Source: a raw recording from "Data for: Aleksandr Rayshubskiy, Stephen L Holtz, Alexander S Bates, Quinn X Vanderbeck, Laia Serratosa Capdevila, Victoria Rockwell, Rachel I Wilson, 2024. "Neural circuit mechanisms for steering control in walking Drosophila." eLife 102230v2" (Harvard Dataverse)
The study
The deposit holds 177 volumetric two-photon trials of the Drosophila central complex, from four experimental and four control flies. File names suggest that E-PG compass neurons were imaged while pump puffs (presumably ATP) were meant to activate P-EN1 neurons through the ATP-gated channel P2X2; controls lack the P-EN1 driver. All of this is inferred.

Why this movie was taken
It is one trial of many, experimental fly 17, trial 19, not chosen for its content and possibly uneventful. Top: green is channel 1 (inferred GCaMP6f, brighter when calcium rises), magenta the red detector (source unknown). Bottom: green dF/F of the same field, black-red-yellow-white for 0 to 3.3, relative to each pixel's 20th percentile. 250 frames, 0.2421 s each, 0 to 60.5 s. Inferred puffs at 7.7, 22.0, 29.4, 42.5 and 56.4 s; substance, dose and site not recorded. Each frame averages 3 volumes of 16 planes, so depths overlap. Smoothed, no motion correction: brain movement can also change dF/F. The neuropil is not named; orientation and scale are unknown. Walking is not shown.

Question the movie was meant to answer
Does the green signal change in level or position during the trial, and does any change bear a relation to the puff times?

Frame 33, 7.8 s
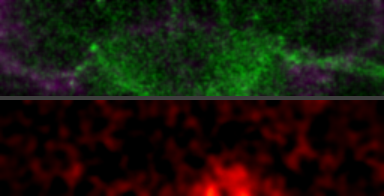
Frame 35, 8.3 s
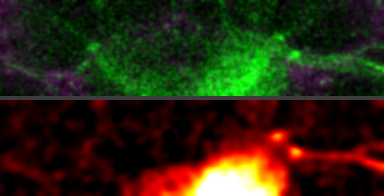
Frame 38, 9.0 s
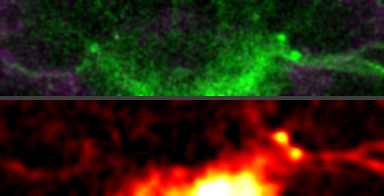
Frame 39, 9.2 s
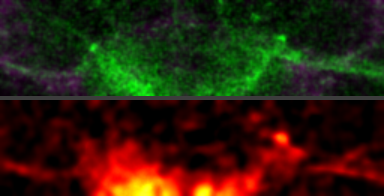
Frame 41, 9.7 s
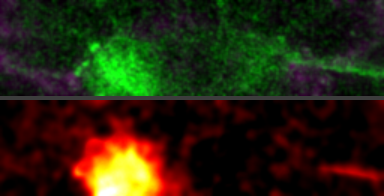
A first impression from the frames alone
After the forced surge, the bump may return to the side it held before the puff. Seen: before puff five the bump was in the opposite patch (55.9 s), and after the bundle-side surge it went back there (58.1-59.0 s). Before puff three weak activity was in the bundle-side interior (29.2 s), and activity later regathered there (32.8-34.5 s). Puff two followed weak activity opposite, and the bump later settled opposite (24.3 s). Puff one is ambiguous: the bundle edge was active at puff time, with the opposite patch briefly active at 7.1 s. Puff four argues against it: the last clear sector was opposite (41.3-41.8 s), yet the later one was in the bundle-side interior. Inference: the return could reflect a stored or sensory heading reference, or a compensatory turn by the fly that brings the compass back to its goal. A steering study would look for such a turn. The notes treated the exit direction as variable and did not compare it with the starting position.

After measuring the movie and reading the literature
Forced compass jumps sometimes undo themselves; already published
After a chemical puff pushes the fly's internal compass to a fixed spot, the compass went back near its earlier position after about half of the 10 large jumps measured here, no more than shuffled pairs would give; the paper behind these data already reports such returns and attributes them to corrective turns by the fly.

What could not be tested comes first. The idea that the fly steers its compass back needs walking data, which these movies lack, and the test that could be run, true against shuffled pre/post pairs, does not support a puff-specific return (5 of 10 against 40% expected, p=0.26).

The fly's compass is a bump of E-PG activity on a ring. Puffing ATP onto PEN1 neurons pushes it, as if the fly had turned. Following the bump in 16 sectors, I found that all five puffs in this trial force it to the same place, 134-148 deg. What follows varies. Of three large jumps, one is clearly undone (puff five), one is undone only briefly before the bump leaves again (puff two), and one is followed by a move to the other side (puff four). Puffs one and three displaced the bump too little to test; after puff one it went to a place it had not held just before. The reader's frames are described fairly, including the contrary case, but the rule is not established here.

In four experimental movies from two flies, 5 of 10 large jumps end within 45 deg of the start and 3 of 10 within 30 deg. Random times would give 25% and 20% (p=0.06 and 0.30). At a stricter starting-amplitude cut-off the 45 deg figure is 5 of 9, p=0.037, but that cut-off drops a puff that did not return. Shifting or cropping the ring mask leaves 5-6 of 9-10. All starts lie at 216-300 deg, because puffs were timed by hand for large jumps to a nearly constant site; "return" and "exit left" are therefore hard to tell apart. In one control movie, without a clear puff-locked surge, the bump leaves and comes back on its own (11 of 13 overlapping triggers), so a return needs no forced jump.

Projection, averaging and motion do not explain the moves: shifts are a few pixels at most and no frames repeat. The cut-off lower ring does make angles near the bottom approximate.

The source paper, PMC12279373, already reports the phenomenon with the measurements missing here: PEN1 stimulation makes the bump jump, a compensatory turn returns it in 40% of trials, turn direction depends on jump direction, and DNa02 fires beforehand; Figure 4 captions indicate returning and non-returning trials are plotted. It credits Green et al. 2019, which I could not open, with the earlier demonstration.

Seen: variable return after a fixed forced jump. Inferred from the paper: that returns come from steering. Nothing new remains.

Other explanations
1. Ordinary wandering between habitual positions, not tied to the puff. For: control 11 of 13 spontaneous returns, though triggers overlap and it is one movie; shuffled pairs match nearly as well as true pairs; the paper gives 35% return in controls, which it too reads as goal correction. Against: modest, non-significant excess over random times in experimental movies. About 0.35 for a given return.

2. Stereotyped exit from the fixed forced site, left via the bottom or right via the bundle side, whatever the start. For: all 10 testable starts lie at 216-300 deg, so "return" and "exit left" are nearly the same; 4 of 10 instead ended over 120 deg from the start. The clustering is expected because puffs were timed by hand for a large jump to a nearly constant site. Against: the paper finds opposite turns after opposite jumps. About 0.2.

3. Internal or visual reset without a turn. Untestable here. About 0.05.

4. Brain motion, depth averaging or display. Unlikely: shifts are a few pixels at most, and fixed landmarks stay while sectors change (frames). Averaging 3 volumes and 16 planes can blur timing by about 0.24 s and merge depths, and the cut-off lower ring biases angle, but results hold under six other ring masks. Under 0.02.

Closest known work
PMC12279373 (opened): the source paper and nearest known work. Same preparation, same finding, with turning and DNa02 recordings that the movie lacks. Difference: it analyses only trials with a stable bump beforehand, which this trial's weak pre-puff activity often does not show. Nothing is left as new.

Green et al. 2019: cited in PMC12279373 as the earlier report of PEN1-evoked bump jumps followed by compensatory turns. My searches did not return it; not opened, known only through the source paper's statements.

PMC10881397 (opened, passages): flies make a compensatory turn back to their goal after a 180 deg jump of the visual environment; P2X2/ATP used on PFL2 cells. Differs: the world is jumped, not the bump through PEN1.

PMC10881393 (not opened; abstract only): circuit comparing heading with goal to produce a steering signal.

PMC5440168 (opened, word search only; no P2X2 experiment found): abstract describes turn-tuned neurons that update the compass.

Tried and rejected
Pre/post phase similarity in eight window combinations, all experimental puffs: best mean cosine 0.27 against 0.07, p=0.09, n=15; with a 2 s pre window p 0.59-0.75. Control puffs gave a low similarity (mean cosine -0.38 at 1.5-4 s, p=0.995 for an excess), so control puffs are not followed by a return; that comparison favours the experimental group, but control puffs caused no surge to return from.

Closest-approach scoring dropped: a wandering bump gets close by chance (4 of 9 control puffs within 10 deg).

Robustness: the base decoder and six variants (ring centre shifted four ways, bottom 14 rows removed, outer radius reduced). At 45 deg, 5-6 of 9-10 return; shuffle p 0.05-0.31, random-time p 0.008-0.09 at the 1.0 cut-off. Two variants reach shuffle p of 0.05-0.07 (bottom removed, centre 10 px left), and each drops a non-returning puff below cut-off. At 30 deg no variant is significant. Thresholds were set after seeing the data and are uncorrected.

